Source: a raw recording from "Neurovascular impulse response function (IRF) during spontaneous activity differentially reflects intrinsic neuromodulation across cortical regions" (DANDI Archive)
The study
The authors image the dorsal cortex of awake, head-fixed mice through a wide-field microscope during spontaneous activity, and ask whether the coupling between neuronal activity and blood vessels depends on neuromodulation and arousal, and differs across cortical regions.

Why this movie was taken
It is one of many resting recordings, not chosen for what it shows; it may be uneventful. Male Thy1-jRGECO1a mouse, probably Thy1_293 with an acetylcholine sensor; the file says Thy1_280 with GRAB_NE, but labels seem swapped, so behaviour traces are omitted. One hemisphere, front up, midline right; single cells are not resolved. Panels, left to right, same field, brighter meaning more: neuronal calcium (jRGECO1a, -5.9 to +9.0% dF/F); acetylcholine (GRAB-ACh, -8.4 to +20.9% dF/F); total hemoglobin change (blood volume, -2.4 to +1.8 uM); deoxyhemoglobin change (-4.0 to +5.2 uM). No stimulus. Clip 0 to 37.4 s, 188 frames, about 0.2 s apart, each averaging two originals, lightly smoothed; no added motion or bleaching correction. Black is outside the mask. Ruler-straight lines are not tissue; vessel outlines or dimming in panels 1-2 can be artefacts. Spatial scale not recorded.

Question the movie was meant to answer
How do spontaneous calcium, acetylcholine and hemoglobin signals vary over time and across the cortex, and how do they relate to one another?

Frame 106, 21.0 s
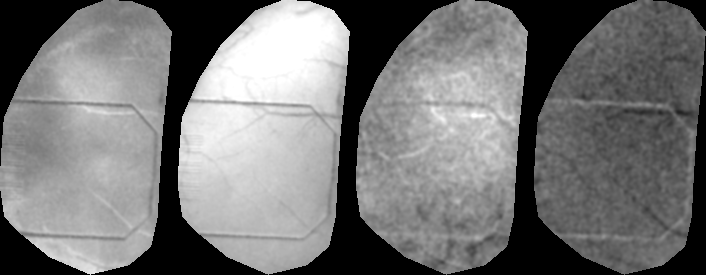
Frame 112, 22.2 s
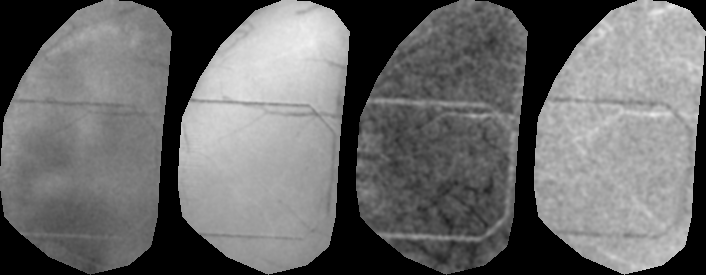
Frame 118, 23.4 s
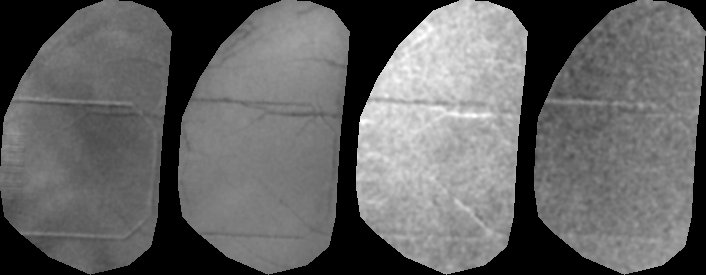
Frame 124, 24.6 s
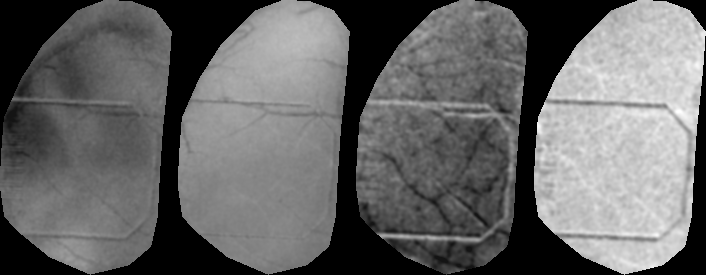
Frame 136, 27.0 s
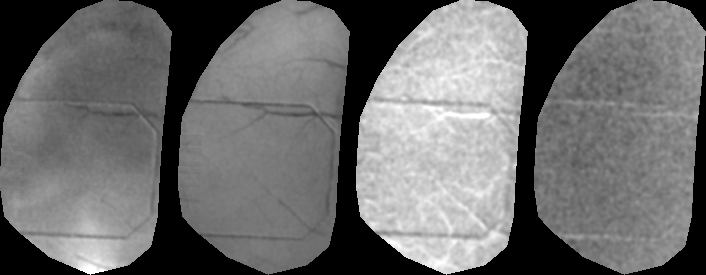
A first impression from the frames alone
Strong local bursts get a clear focal vascular response at high acetylcholine and a blurred one at the acetylcholine minimum. Seen: the centromedial burst is followed at 21.0-21.2 s by blood retained over much of the same territory, while surrounding and posterior cortex lose blood. The compact lateral burst at 35.2 s is followed at 36.2-36.4 s by a broad rise with only a mild posterolateral and lateral lead and no matching focal patch. GRAB-ACh is near its clip maximum in the first case and near its minimum in the second. Inference: the gain or sharpness of local neurovascular coupling may depend on cholinergic or arousal state. Alternatives: the 20 s burst is larger and longer, the regions differ, and the second response falls on a rising hemispheric swing that could hide it.

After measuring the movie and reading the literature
Burst size mostly explains the local blood patch
In one mouse recording a long burst of cortical activity at high acetylcholine was followed by an obvious local patch of blood and a very brief burst at low acetylcholine was not; most of that contrast is expected from the size of the bursts, and 62 bursts in six movies give no sign that acetylcholine sets the response, although only large effects could have been seen.

Active cortex draws in blood locally about a second later, while blood volume across the whole hemisphere also swings. The first reader contrasted a centromedial burst near 20 s, at high acetylcholine, which left a clear blood patch, with a lateral burst at 35.2 s, at the acetylcholine minimum, which did not, and suggested that acetylcholine or arousal sets local coupling.

The contrast is visible. At 20 s calcium stays raised for about two seconds and saturates the display; residual blood volume there rises to +0.61 uM at 21.0 s, with the blood map matching the calcium map from 0.8 s earlier at r=0.84. The lateral burst lasts about one 0.2-s frame, with a calcium integral of 0.77 against 3.37 %.s. After it, the hemisphere shows a pattern like the calcium map (r=0.58), but mostly outside the patch; the patch itself rises only 0.066 uM, within noise.

The deciding test cannot be run: of 62 bursts in six movies, one is brief at high acetylcholine, against 16 brief at low. One result also goes the first reader's way. Within the patches alone, gain is 1.55 for the first burst and 0.74 for the second, nominal p=0.011 from only 5-9 independent windows. The centromedial region already has the higher gain at other times (1.31 against 1.08), and clipping inflates it further.

Against the acetylcholine reading, one kernel fitted without either burst predicts both whole-hemisphere patterns with equal scaling, 1.20 and 1.18, and expects at most 0.08 uM from the lateral frame, under a background of about 0.2 uM. Across 62 bursts, blood in the patch follows the prediction (slope 1.09) with no detectable acetylcholine interaction (0.07, interval -0.52 to 0.70); 0 of 6 movies show a significant link, though 5 of 6 are weakly positive. Blood follows the calcium integral positively in 6 of 6. Simulated acetylcholine effects were caught only when large, so moderate ones stay open.

The record says that calcium-based prediction fails at high arousal with high norepinephrine; the paper was not found. Linear convolution and global swings over smaller local responses are in print (PMC10592480; PMC4922613).

Seen: a large burst with a patch, a tiny burst without a clear one, and a response that follows burst size. Untested: cause, arousal and regional mechanism. The most economical reading is ordinary coupling with bursts of unequal size. This pair does not support acetylcholine control, and these clips exclude only a strong effect.

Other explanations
1. Coupling gain rises with ACh or arousal (about 12% that it contributes materially). For: patch gain 1.55 against 0.74, crude ROI ratio 0.18 against 0.086, main-movie tertiles 0.93/1.03/1.08, positive sign in 5 of 6 movies. Against: whole-map gains equal, with B higher in 1.4-s windows (1.47 against 1.23); 0 of 6 movies significant; other4 falls 1.35 to 0.79.
2. Region (about 35% as a secondary factor). Outside the events the A region already has gain 1.31 and B 1.08, about 0.23 of the 0.80 patch difference (my subtraction). Calcium clipping inflates A further.
3. Masking by the hemispheric swing at 36 s: part of the main explanation; subtraction raises a matched map but not a clear patch.
4. Hemoglobin or motion contamination of calcium (about 3%): calcium patches precede HbT and lack vessel outlines.
5. A's patch is partly dilation begun at 19 s: residual HbT and medial calcium both rise before 20 s, so part of it belongs to the earlier activity.

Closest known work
Nearest opened: PMC10592480 (passages). Wide-field neural and HbT imaging in awake mice; neural events are followed by HbT rises in almost all regions, consistent with linear convolution. Same: local events, local HbT, linear kernel. Differs: no ACh sensor; regional kernel consistency not fully evaluated. Left as new: only a weak null on ACh dependence.
PMC4922613 (opened, passages): local hemodynamics plus a larger global component that follows pupil. Same: a global swing hides local responses. Differs: visual stimuli, no calcium or ACh.
PMC7758068 (opened, passages): neural-HbT coherence higher in NREM than awake rest. Differs: sleep states, electrophysiology.
PMC11177117 (opened, passages): instrument paper with jRGECO1a, GRAB-ACh and hemoglobin; no ACh-split kernel in the passages read.
PMC10371106 (opened, passages): serotonergic and noradrenergic effects on hyperemia; no ACh test in the passages read.
PMC11209646 (not opened, abstract): arousal relates differently to voltage and hemodynamic networks.

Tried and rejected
Raw ROI traces: dominated by the hemispheric swing. ROI ratio 0.18 against 0.086: favours the first reader, but B's rise is a third of its null SD. Spatial width (area above half maximum): A 0.18 predicted and observed; B 0.17 predicted, 0.07 observed, so no extra blurring at low ACh, though noisy. ACh tertile gains: no common direction over 6 movies. Bursts that fail the rule: 4 of 62 have non-positive patch HbT, 6 of 62 have map r of 0.3 or below, and 12 of 62 have gain outside 0.5-2. Gain above 1: 21 of 37 in the low ACh half, 15 of 25 in the high half.
Could processing produce it? The source is the authors' dF/F and hemoglobin estimate, cut to about 37 s, two frames averaged, smoothed and clipped to 8 bits. Averaging to 0.2 s blunts the brief burst; clipping understates A's calcium and so inflates A's gain; subtracting the mean forces some negatives (including part of the medial dip at B); the excerpt supplies only one burst of each kind. These could exaggerate the A-B difference but not create A's patch, which is visible in the raw HbT frames. Bursts are not independent (1.2 s minimum spacing). ACh rank is per clip.

